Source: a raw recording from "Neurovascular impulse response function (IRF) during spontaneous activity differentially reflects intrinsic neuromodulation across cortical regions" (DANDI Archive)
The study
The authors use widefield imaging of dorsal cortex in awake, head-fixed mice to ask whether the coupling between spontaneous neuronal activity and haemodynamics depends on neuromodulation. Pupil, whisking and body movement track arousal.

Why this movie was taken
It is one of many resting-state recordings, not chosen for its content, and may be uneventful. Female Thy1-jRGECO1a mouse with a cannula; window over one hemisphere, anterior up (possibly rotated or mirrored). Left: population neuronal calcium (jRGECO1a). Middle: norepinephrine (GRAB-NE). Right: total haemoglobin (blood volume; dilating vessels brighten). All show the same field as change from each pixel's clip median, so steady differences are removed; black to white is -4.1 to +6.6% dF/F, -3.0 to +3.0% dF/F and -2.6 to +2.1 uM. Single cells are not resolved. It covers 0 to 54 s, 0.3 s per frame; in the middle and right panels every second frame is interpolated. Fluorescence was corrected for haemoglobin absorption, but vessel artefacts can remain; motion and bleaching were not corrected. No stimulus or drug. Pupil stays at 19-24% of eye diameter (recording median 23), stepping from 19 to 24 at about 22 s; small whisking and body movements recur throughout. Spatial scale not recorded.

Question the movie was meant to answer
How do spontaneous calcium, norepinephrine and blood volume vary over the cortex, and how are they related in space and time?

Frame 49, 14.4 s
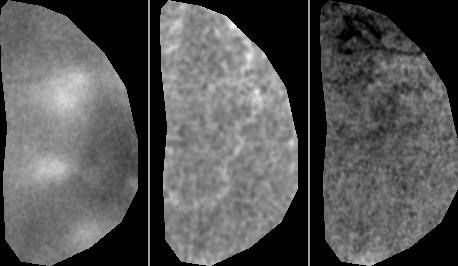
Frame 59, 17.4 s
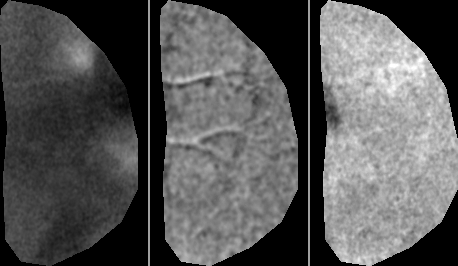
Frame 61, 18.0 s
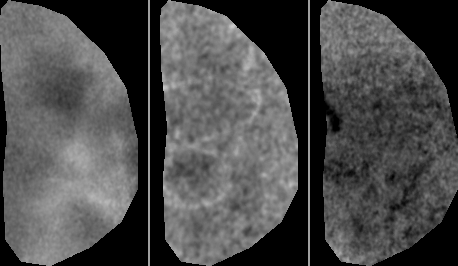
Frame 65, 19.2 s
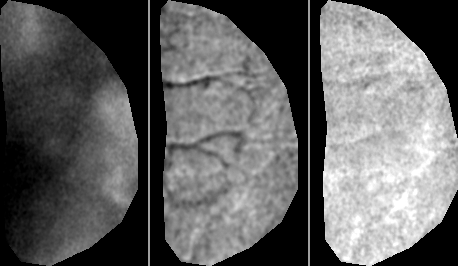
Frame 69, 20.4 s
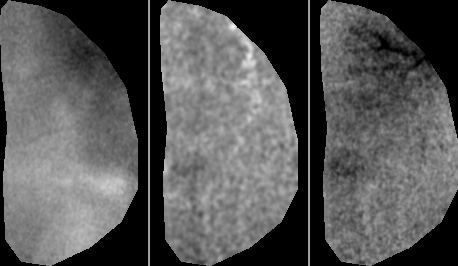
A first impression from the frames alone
Large anteromedial activations come with activity at the posterolateral margin while lateral cortex lags behind. Seen: at 14.4, 23.1, 49.2 and 54.0 s the central or anteromedial cortex and the posterolateral margin are active together, with lateral cortex weaker; 36.9 s shows a weaker version. From the notes: the posterior margin burst at 21.9-22.2 s, before the 22.8 s activation, and at 43.8 s, before the 45.0 s activation. Inference: the margin may be one end of a distributed network, or an early marker of an arousal- or movement-related recruitment that then fills the hemisphere. Its position suggests visual or neighbouring association cortex, but no map confirms this.

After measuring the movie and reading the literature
Two distant cortex zones often brighten together
In one resting mouse, a front-middle zone of the cortex and a zone at its back outer edge brightened together in 10 of 12 strong front-middle flares, but the area between was quiet in only 3 of those 10, and neither zone reliably came first.

Limits first. The causal test, aligning single events to raw movement traces, cannot be run: behaviour exists only as 2 s means. The substitute partly opposes a movement account, because removing body movement and whisking leaves the two zones just as correlated in this clip (0.60 to 0.61). The lead and the lateral delay also came out against the claim.

What is seen: the anteromedial cortex and a patch at the posterolateral edge flare together. In 10 of 12 anteromedial peaks the edge is active within 0.3 s, where chance gives about 4 and rarely more than 6. They correlate at 0.60 at zero lag, twice either zone's correlation with lateral cortex, and at 0.55 once lateral signals are removed. The patch is not a rim effect, and local blood volume follows it by about 0.9 s. Median subtraction, smoothing and clipping could not produce the pairing.

What is weaker: the quiet lateral strip occurs in only 3 of the 10 co-events, and the five quoted frames show it more clearly than the whole clip does. With the whole-field mean removed the pair has no excess correlation (-0.10), a test biased downwards. The edge does not reliably fire first: two of four margin-dominant bursts were followed by anteromedial activity, and no other movie shows a lead above chance.

Repeatability: co-events exceed chance in both other clips of the same mouse (7 of 8, 6 of 8), but in none of four hemisphere recordings of a second mouse, although zero-lag correlation is above null in all. One clip of that mouse shows the complete layout in both hemispheres during its strongest body movement. The co-event claim is therefore limited to one mouse.

What is inferred: the zones probably are limb sensorimotor and visual cortex, recruited around small movements and the accompanying arousal. For this, the joint signal rises with movement and whisking in all seven hemisphere recordings, and 8 of 10 co-events here lie in bins of above-median body movement. Against it, only 5 of 10 lie in above-median whisking bins, only 1 of 6 in the blockade clip, and lateral regions sometimes follow movement too. I put it at 55%, with a shared arousal or ongoing fluctuation, not needing movement, as the main rival at 30%.

Nearest known work is PMC10592480, in which paw and visual regions activate at locomotion and twitches activate broader sensory areas in the same indicator line. What remains new is a small-movement, resting instance involving the posterolateral edge in one mouse. The source paper could not be found; its record does not mention this. Low interest.

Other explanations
1. Shared cortex-wide arousal or ongoing fluctuation with unequal regional gain, not requiring movement. For: removing the mean leaves r=-0.10; movement removal does not reduce the link in 3 of 3 clips of this mouse by much. Against: partial r 0.55 given lateral cortex; pupil correlations weak (0.15, 0.34). About 30%, and it overlaps with the favoured account.
2. A specific long-range network between the margin and sensorimotor cortex. For: partial r 0.39 with medial posterior cortex removed; within-2-s correlation 0.61 here. Against: not present after mean removal; lateral-controlled partial absent in rec_16137834 (0.08, null 0.28), in the left hemisphere of rec_16137878 (0.07, null 0.15) and of rec_16137863 (-0.05, null 0.12), marginal in the right of the latter (0.17, null 0.15). About 10%.
3. Margin as an early marker. For: 2 of 4 margin-dominant bursts; 3 of 7 followed and 0 of 7 preceded. Against: equal to chance limit, symmetric lags, 0 of 4 movies repeat. Under 5%.
4. Edge, motion or haemoglobin artefact as the whole cause. For: the mutant sensor movie shows margin-anteromedial r 0.82-0.93, and haemoglobin 0.76 and GRAB 0.82 here, so shared signal exists in other channels. Against: that signal is nearly uniform (mutant margin-lateral 0.74-0.89), while calcium bursts are focal and followed locally by haemoglobin. Under 5%.

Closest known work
PMC10592480 (opened), nearest: awake spontaneously behaving Thy1-jRGECO1a mice under widefield imaging. Same: forepaw and hindpaw regions and visual cortex are activated at spontaneous locomotion; small startles or twitches activate broader sensory regions; patterns tend to be bilaterally symmetric; haemodynamics follow. Differs: wheel locomotion; the passages read do not single out a posterolateral margin or a lateral gap. Left as new: only that a posterolateral patch joins anteromedial flares during rest with small movements, counted in one mouse.
PMC11136495 (opened): two-photon pan-cortical imaging aligned to twitch, whisk and walk; related behaviour link, cellular scale.
PMC6510533 (opened): ongoing bilateral fluctuations in all areas, strongest near the midline; bears on rival 1.
PMC5648115 (opened): awake GCaMP6 seed connectivity; no such event in the passages read.
PMC11177117 (opened): imaging method with jRGECO1a and a green GRAB sensor; does not report this in the passages read.
PMC8324299 (not opened, abstract): widespread movement-related activity in a task.
PMC6596702 and PMC7375907: could not be opened.

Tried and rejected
Margin lead by lags, Granger, bursts: not general. Lateral delay: rejected. Rim artefact: rejected. Movement as a sufficient cause: not supported in this mouse. First GRAB/haemoglobin comparison had a 10 px panel offset (overlap 0.85); redone at overlap 1.0, only that is used. First multi-movie run crashed, rerun as a check. GRAB follows local calcium with gain 0.05-0.09, so it is not a clean control. Regions in other movies were scaled from the mask outline; in the two-hemisphere animal the posterior lateral region may overlap visual or the margin's own area (r up to 0.83 with the margin), which weakens lateral-controlled partials there. Peak counts differ (12 or 13) because thresholds differ.
Processing: panels are side by side, not a projection. Clip-median subtraction removes steady levels and cannot create zero-lag pairing; smoothing of 0.8-1.5 px cannot join regions about 130 px apart; clipping affects size only. Calcium was sampled every third 10 Hz frame, so a lead under 0.3 s is invisible. The excerpt (54 s of 600 s) limits event counts and the 54.0 s event is cut off by the clip end. Shared residual haemoglobin correction could add to the zero-lag correlation, but not readily make focal bursts.

